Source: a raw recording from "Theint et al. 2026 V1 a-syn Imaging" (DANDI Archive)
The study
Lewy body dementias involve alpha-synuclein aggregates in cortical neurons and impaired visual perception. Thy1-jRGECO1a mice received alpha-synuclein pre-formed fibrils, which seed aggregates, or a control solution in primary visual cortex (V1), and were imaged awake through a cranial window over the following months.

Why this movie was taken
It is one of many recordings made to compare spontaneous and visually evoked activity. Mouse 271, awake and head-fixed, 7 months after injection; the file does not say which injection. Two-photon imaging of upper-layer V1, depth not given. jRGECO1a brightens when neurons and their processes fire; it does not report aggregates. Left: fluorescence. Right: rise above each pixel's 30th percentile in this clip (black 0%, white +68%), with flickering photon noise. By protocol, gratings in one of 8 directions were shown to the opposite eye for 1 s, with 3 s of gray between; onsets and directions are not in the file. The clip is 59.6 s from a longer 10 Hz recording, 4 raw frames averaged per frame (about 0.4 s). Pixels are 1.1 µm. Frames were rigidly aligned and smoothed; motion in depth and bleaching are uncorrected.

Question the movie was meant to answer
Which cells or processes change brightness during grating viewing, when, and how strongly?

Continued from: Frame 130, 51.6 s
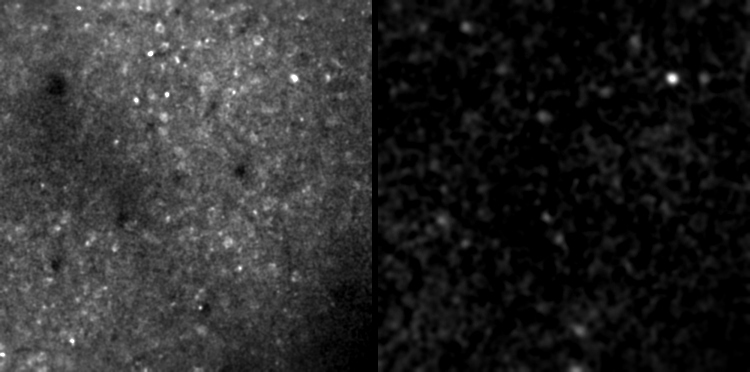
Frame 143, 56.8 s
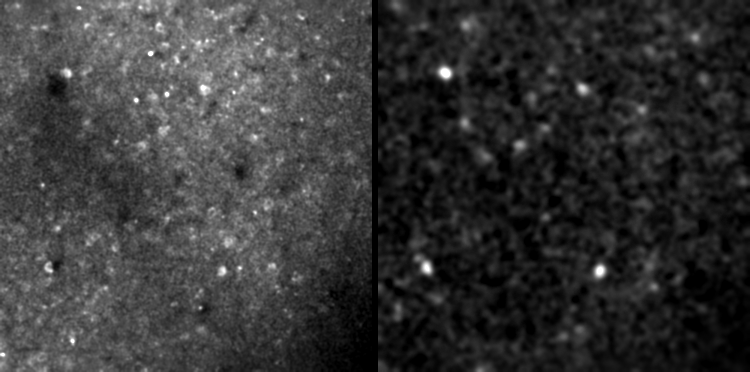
The network sinks into a lull, shallower than those at 38.0 and 50.0 s, then restarts with shared activity followed by strong firing handed between cells. The upper-right cell halves at 52.0 s and is near baseline at 52.4 s, an ordinary clearance, while a lower-edge cell fires briefly at 52.0 s. Almost nothing stands out at 53.2 s.

By 54.4 s neuropil rises widely and one lower-central cell fires strongly. That cell is quiet at 55.2 s, while an upper-middle soma, rising from 54.0 s, stays raised through 56.8 s, suggesting sustained or repeated spiking. Lower-left cells flare at 54.8 and 55.6 s, and two top cells peak by 56.0 s and fade. By 56.8 s three others flare: the repeated burster beside the upper-left gap, a ringed lower-left soma and a cell low in the centre.

These three also rose together weakly at 24.8–25.2 s, about 32 s earlier, and the upper-middle soma's rise at 54.8 s matches one at 22.8 s. The same direction returning after eight stimuli would explain this. The low at 53.6 s also falls on the 4 s cycle, so visual drive is now the likeliest source of the repeating part, with other firing laid over it.

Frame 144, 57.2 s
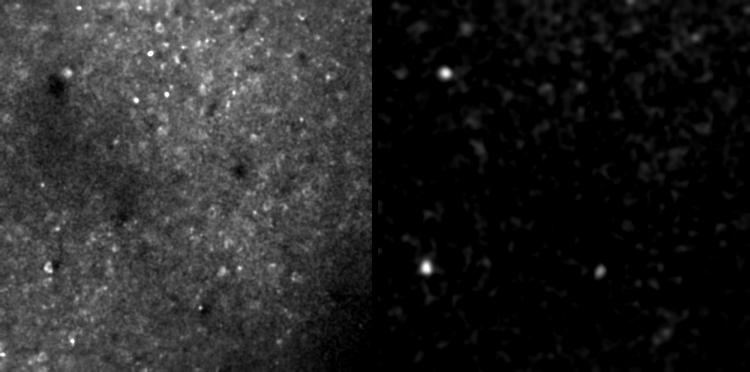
The network loses its shared activity within 0.4 s, but three neurons outlast it, probably because common input lapses while they keep spiking. Neuropil falls by about 9% across the field, most completely through the middle and lower tissue, leaving only a faint rise toward the top. The repeated burster beside the upper-left gap and the ringed lower-left soma both stay strongly raised; jRGECO1a would lose most of its signal in this time if spiking had stopped, so continued firing is likely. The low central cell drops to roughly half its rise, so its spiking is probably tapering off. The upper-middle soma, raised since 54.0 s, is nearly at baseline, and the weaker sites around it are gone.

The vessel gaps and steady specks look alike in both frames, so the fall is probably real. It comes 3.6 s after the last low, in the usual part of the 4 s cycle. The lower-left soma also stayed raised from 24.8 to 25.2 s, 32 s before, which fits a response to a repeated direction. The cells' unequal decline shows that each still keeps its own time course.

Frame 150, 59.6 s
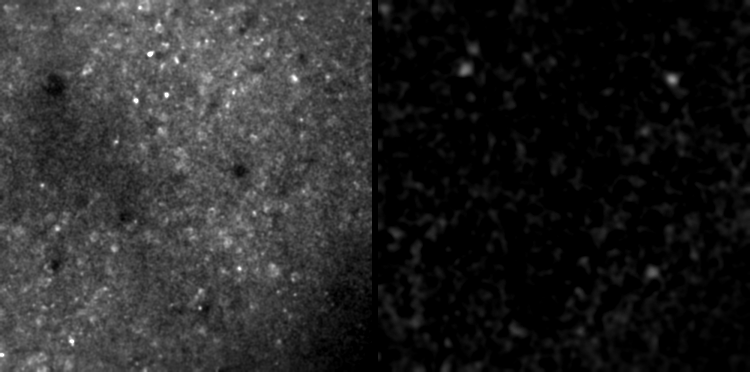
The network fires one more staggered burst and then thins to a few weakly active cells, this time with little shared rise. Neuropil lifts by only about 2% at 57.6–58.0 s, mostly on the left, so individual neurons dominate. A lower-left cell peaks first; by 58.0 s an upper-middle cell and one at the lower edge reach the display limit. The lower-edge cell then dims over 1.2 s to a low level by 59.2 s, slower than jRGECO1a releases calcium by itself, so its spiking probably tapers. A soma above the low vessel peaks at 58.8 s, a cell right of the upper-left gap at 59.2 s, and the recurrent upper-right cell climbs from 58.4 to 59.6 s.

The two cells still spiking at 57.2 s are halved by 57.6 s and near baseline by 58.0 s, a normal end to a burst; the lower-left ring fades from view because its cytoplasm has dimmed.

The neuropil low at 57.2 s closes a series that, with some exceptions, has returned about every 4 s, although the high points between are less regular. The clip therefore shows brief, sparse firing with a stimulus-paced part, mixed with firing that follows no evident cycle.

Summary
Excitatory neurons in upper-layer V1 combine visual input, recurrent input and behavioural state. When they spike, calcium enters and brightens jRGECO1a, then is cleared within a few tenths of a second. Neuropil pools signals from many dendrites and axons.

The network began nearly quiet (0 s), then fired in sparse, staggered bursts. The most widely shared activity came at 4.0 s, with other broad rises at 11.2, 14.0–15.2, 22.8, 44.4, 50.8 and 56.8 s. Single cells also burst over low neuropil, at 18.4 and 51.6 s. The deepest lulls, at 25.6, 38.0 and 50.0–50.4 s, lay 12–13% below the usual neuropil level. By 59.6 s only a few cells were weakly raised.

Neuropil fell and rose with a 4.0 s period, about 5% from low to high on average, and many cells repeated their firing after 32 s. Steady specks and vessel gaps kept their contrast through the big swings, so depth shifts are unlikely to have made them, though single faint cells could still be affected. Average brightness drifted down about 4%, which slightly inflates early rises.

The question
The movie answers more than it first seems to. It shows which sites brighten and when: scattered somata and small sites, usually for 0.4–2 s, many passing the +68% display limit and the strongest reaching roughly +120%. Others rise much less, and neuropil changes are weak but widespread.

Part of this activity is probably visual. The neuropil rhythm matches the 4 s stimulus cycle, and 42 of 95 active sites followed it, against 1–9% of sites in two black-screen recordings of this mouse. Cells firing at 0.8, 12.8 and 24.8 s fired again at 32.8, 44.8 and 56.8 s. Eight directions at 4 s each take 32 s, so direction-selective responses to a repeated order are likely. Two grating recordings from another mouse also peak at 32 s; the black-screen ones do not. Which direction each cell prefers, and whether it answers the start or end of a grating, cannot be read without the stimulus record. Nothing here shows aggregates or an effect of alpha-synuclein, and the injection is unknown.

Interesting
1. Some neurons repeat after 32 s. The cell beside the upper-left gap flared twice at 0.8–1.6 s and again at 32.8–33.6 s, and rose at 12.8, 24.8, 44.8 and 56.8 s; a top-right cell and a lower-left soma also repeat. Direction preference is the likeliest reason. Confidence is moderate to high for the repeat, moderate for the cause. Test with stimulus times and the direction sequence over the full recording.

2. Neuropil and somata partly separate. Neuropil follows the 4 s cycle most closely, in keeping with reports that neuropil responds to gratings more reliably than nearby somata (PMC5519560), while single cells also burst off cycle, as at 18.4 and 38.4 s. The cycle explains only about a fifth of the neuropil's variation, so behavioural state may supply much of the rest. Confidence is moderate. Test against pupil, running and stimulus records.

3. Most of the sharpest specks persist from 0 to 59.6 s without matching rises. They may be lysosomal sensor, reported for jRGECO1a (PMC4846379, PMC6181368), or autofluorescent lipofuscin. Steadiness is fairly sure, identity is not. Test with spectral imaging, sensor-negative mice and LAMP1 staining, checking separately for aggregates.

